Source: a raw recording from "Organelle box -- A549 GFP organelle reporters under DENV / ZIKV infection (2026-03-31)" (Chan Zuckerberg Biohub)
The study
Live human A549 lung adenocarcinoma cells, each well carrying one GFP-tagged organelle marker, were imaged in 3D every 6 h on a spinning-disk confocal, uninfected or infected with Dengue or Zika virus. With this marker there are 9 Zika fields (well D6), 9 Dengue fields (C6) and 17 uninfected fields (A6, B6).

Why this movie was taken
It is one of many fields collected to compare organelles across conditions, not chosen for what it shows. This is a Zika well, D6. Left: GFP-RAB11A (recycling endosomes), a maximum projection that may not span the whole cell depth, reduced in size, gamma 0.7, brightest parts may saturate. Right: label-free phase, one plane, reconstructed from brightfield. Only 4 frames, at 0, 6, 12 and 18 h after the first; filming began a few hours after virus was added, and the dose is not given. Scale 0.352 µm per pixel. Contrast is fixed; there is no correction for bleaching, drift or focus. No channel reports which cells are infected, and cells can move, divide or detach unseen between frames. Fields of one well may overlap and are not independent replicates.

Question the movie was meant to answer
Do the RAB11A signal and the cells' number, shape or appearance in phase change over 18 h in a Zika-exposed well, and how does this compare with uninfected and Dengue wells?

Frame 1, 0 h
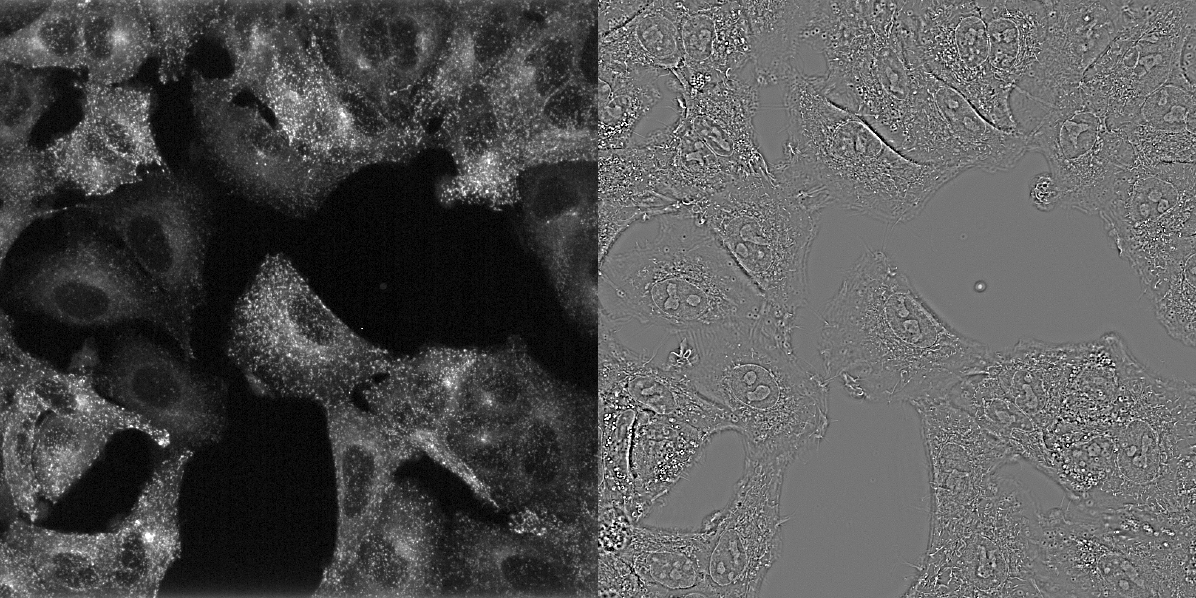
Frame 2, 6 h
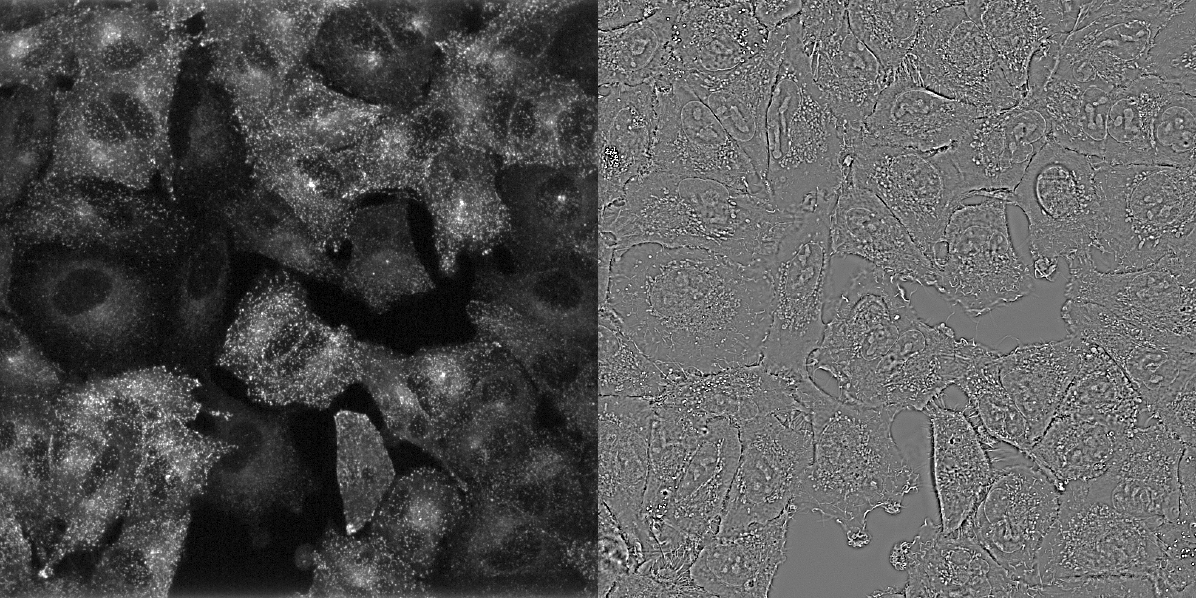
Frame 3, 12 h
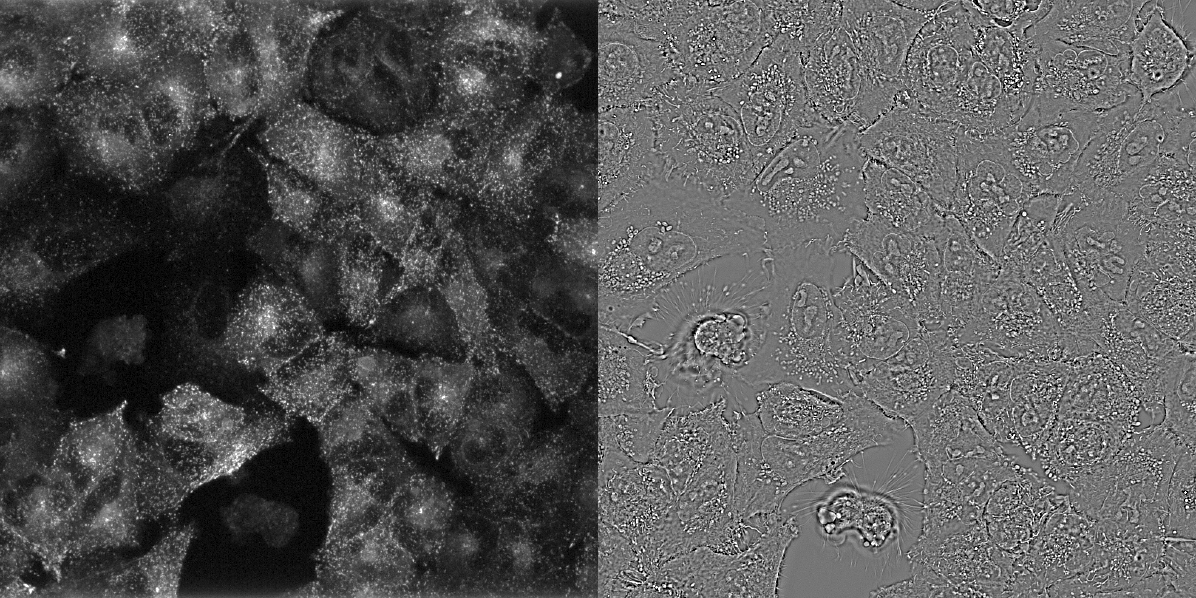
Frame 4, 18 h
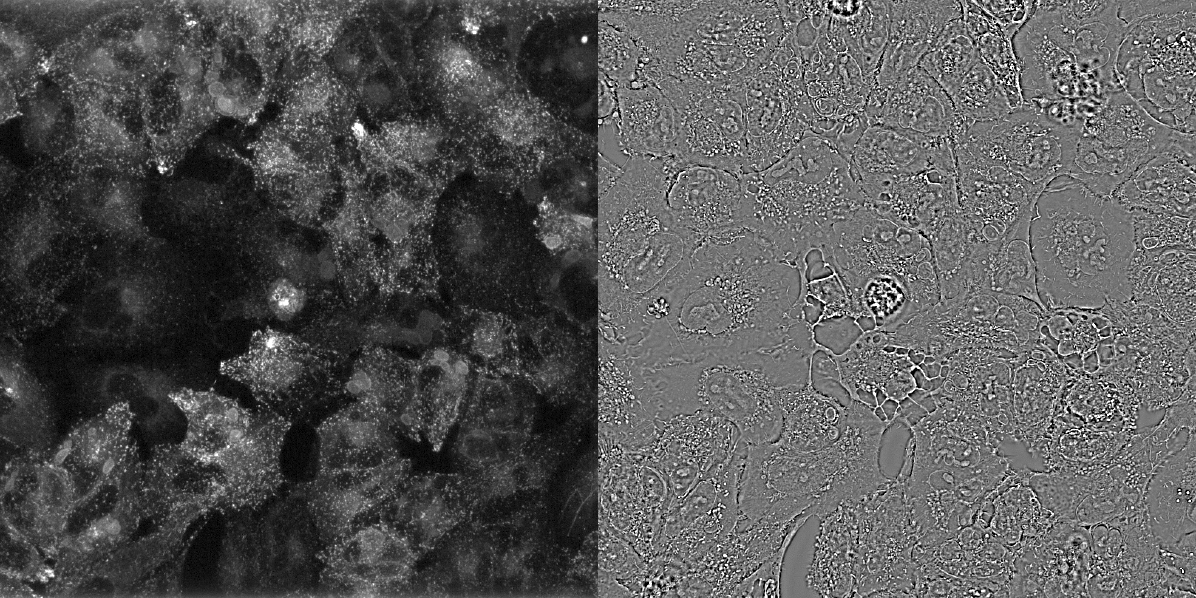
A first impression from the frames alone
Smooth, puncta-free RAB11A lobes appear beside nuclei and become common by 18 h. The frames show evenly labelled, rounded bodies a few µm wide that lack carriers, lie next to nuclear shadows and match the brightness of their own cell. They are rare at 12 h and common at 18 h. The matching brightness suggests they hold the cell's own cytosolic RAB11A and argues against debris engulfed from other cells. They could be stalled dorsal blebs, nuclear lobules or micronuclei that have let in tag, or cytosol-rich zones from which endosomes are excluded. In other infected cells Zika builds a juxtanuclear ER factory that indents the nucleus, so exclusion of recycling endosomes from such a zone is a guess worth testing. Similar lobes were noted in one other Zika field and not recognised in the two uninfected fields or the one Dengue field viewed.

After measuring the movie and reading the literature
Smooth rimmed bodies in late Zika-exposed cells
Eighteen hours into filming, 26 smooth, rounded green bodies lacking the usual RAB11A dots were picked out in three fields of one Zika-exposed well and none over cells in two uninfected fields and one Dengue field, but what they are and whether the virus causes them is untested.

What cannot be settled comes first. Nothing reports which cells are infected, there is one Zika well, and no z-stack or membrane, DNA or lamin stain was available. Identity and cause of these bodies are therefore untested.

RAB11A normally marks small recycling carriers, so cells look peppered with dots. At 18 h smooth rounded bodies without dots lie over the sheet. Among 121 computer-proposed spots sorted with labels hidden, 26 were clear bodies: 26 of 79 in three fields of one Zika well, 0 of 42 in two uninfected fields and one Dengue field. Neighbouring bodies merge into 18 clusters. Blinding was partial. A strict automatic count gave 7, 6 and 8 in Zika fields against 0, 3 and 1 elsewhere at 18 h, and 2, 1 and 2 in Zika at 12 h; it also found 3, 2 and 2 there at 0 h, so it is not specific.

Twenty-two bodies were 3.5-6.3 µm wide with texture 0.14 against 0.37 around them. Contrary to the first reader, they do not match their cell: all 22 are brighter than their surroundings, median 2.5 times. Host and body brightness correlate in the main movie (0.63) but weakly overall (0.39, p=0.07). Lying beside nuclei was not tested.

Could the processing have made them? A maximum projection cannot say whether a body is on, in or under a cell, and can stack cells; thick bodies may also look brighter. But about 15 of 21 show a closed outline in the separate single-plane phase image (by eye), so projection alone is unlikely. An automatic rim score did not capture this well (median zero). Four frames 6 h apart cannot show how they form.

The best reading (about 50%) is stalled blebs or cell fragments accompanying late damage: rounded cells and cells ringed by clear lobes are present in the main field. Smooth dot-poor lobes also protrude over bare glass in uninfected fields, so such lobes are not peculiar to Zika; only their presence over cells differed in my counts. Tag-admitting nuclear lobes remain possible (about 20%). A replication factory fits poorly, as main compartments are larger and ER-dense (PMC10754076).

The nearest opened work in the same virus and cell type reports rounding from about 24 h (PMC9431523). Left as new is a description of these RAB11A-filled bodies, not a mechanism. All 35 fields scored blind, a second Zika well, z-stacks and stains would decide.

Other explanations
1. Nuclear lobes or micronuclei that admit tag (about 20%). For: dim bodies at main 327,271 and 409-430,318-334 lie by nuclei with thin nucleus-like outlines; lobulated nuclei at 12 h (not counted). Against: main nuclei stay GFP-dark, no nucleoli seen in bodies, many have a bright GFP rim. Not tested: no DNA or lamin stain.
2. Fragments of other cells, adhering or engulfed: a sub-case of the best explanation that I cannot separate. The reader's argument against it (matching brightness) failed: ratios 1.4-5.4. The partial brightness correlation (0.63 main, 0.39 all) leans toward own-cell origin but does not establish it.
3. Endosome-free cytosol or ER replication factory (about 8%). Against: sharp outlines, area about 10-30 µm² from diameters versus 50-300 µm² for main compartments (PMC10754076). That paper also describes smaller ER clusters, so size alone is not decisive; GFP is raised, not reduced.
4. ER vacuoles of paraptosis (about 4%): expected GFP-dark; these are filled.
5. Projection or display artefact (about 5%): see full report.
Unknown: about 13%.
Separate question of cause: a D6 well effect (health, crowding, line drift) cannot be excluded with one Zika well. Cover at 18 h was 0.83-0.93 in Zika, 0.88 and 0.92 in uninf2_7 and DENV_1, but only 0.68 in uninf1_2, so that field is a weaker control.

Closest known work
Nearest in virus and cell type: PMC9431523 (opened at passages). Zika in A549: impedance falls from about 24 h with cell rounding, detachment by about 60 h. Same virus and cells; the passages read do not describe these bodies. What is left as new is only the description of dot-poor, RAB11A-tag-filled rimmed bodies over still-spread cells.
PMC10754076 (opened at passages): live ER imaging in Zika infection, perinuclear main compartments 50-300 µm², plus smaller clusters. Differs: ER-dense, different marker.
PMC7508361 (opened at passages): Zika in human myoblasts, caspase-independent paraptosis-like vacuoles and nuclear alterations, TUNEL-negative. Differs: vacuoles linked to dilated ER, not tag-filled bodies; warns against assuming apoptosis.
PMC3206950 (opened at passages): large cytoplasmic blebs coupled to nuclear budding and micronuclei in tumour cells. Differs: no Zika, no RAB11; links the bleb and nuclear readings.
PMC5425256 (abstract only): blebbing is frequent in viral cytopathic effect; vaccinia mechanism.
PMC9124743 and PMC6500006 (abstracts only): Rab11 in coronavirus egress; Zika entry through endosomes. Different structures.

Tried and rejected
First disc-contrast detector picked up image edges and perinuclear endosome clusters and gave no separation of conditions (18 h: 46/41/49 in Zika, 37/30 in uninfected; its Dengue total was cut off); dropped. One detector run printed nothing. The broad detector (54/47/65 in Zika, 37/32/38 in others at 18 h) was mostly ordinary perinuclear cytoplasm, hence sorting with labels hidden. The phase-rim score was insensitive, median zero. Shuffled whole frames gave clear bodies only in Zika frames at 12 and 18 h, with the doubtful cases listed above. Ten literature searches found no description of this form in titles, abstracts or openings; absence there is weak evidence.

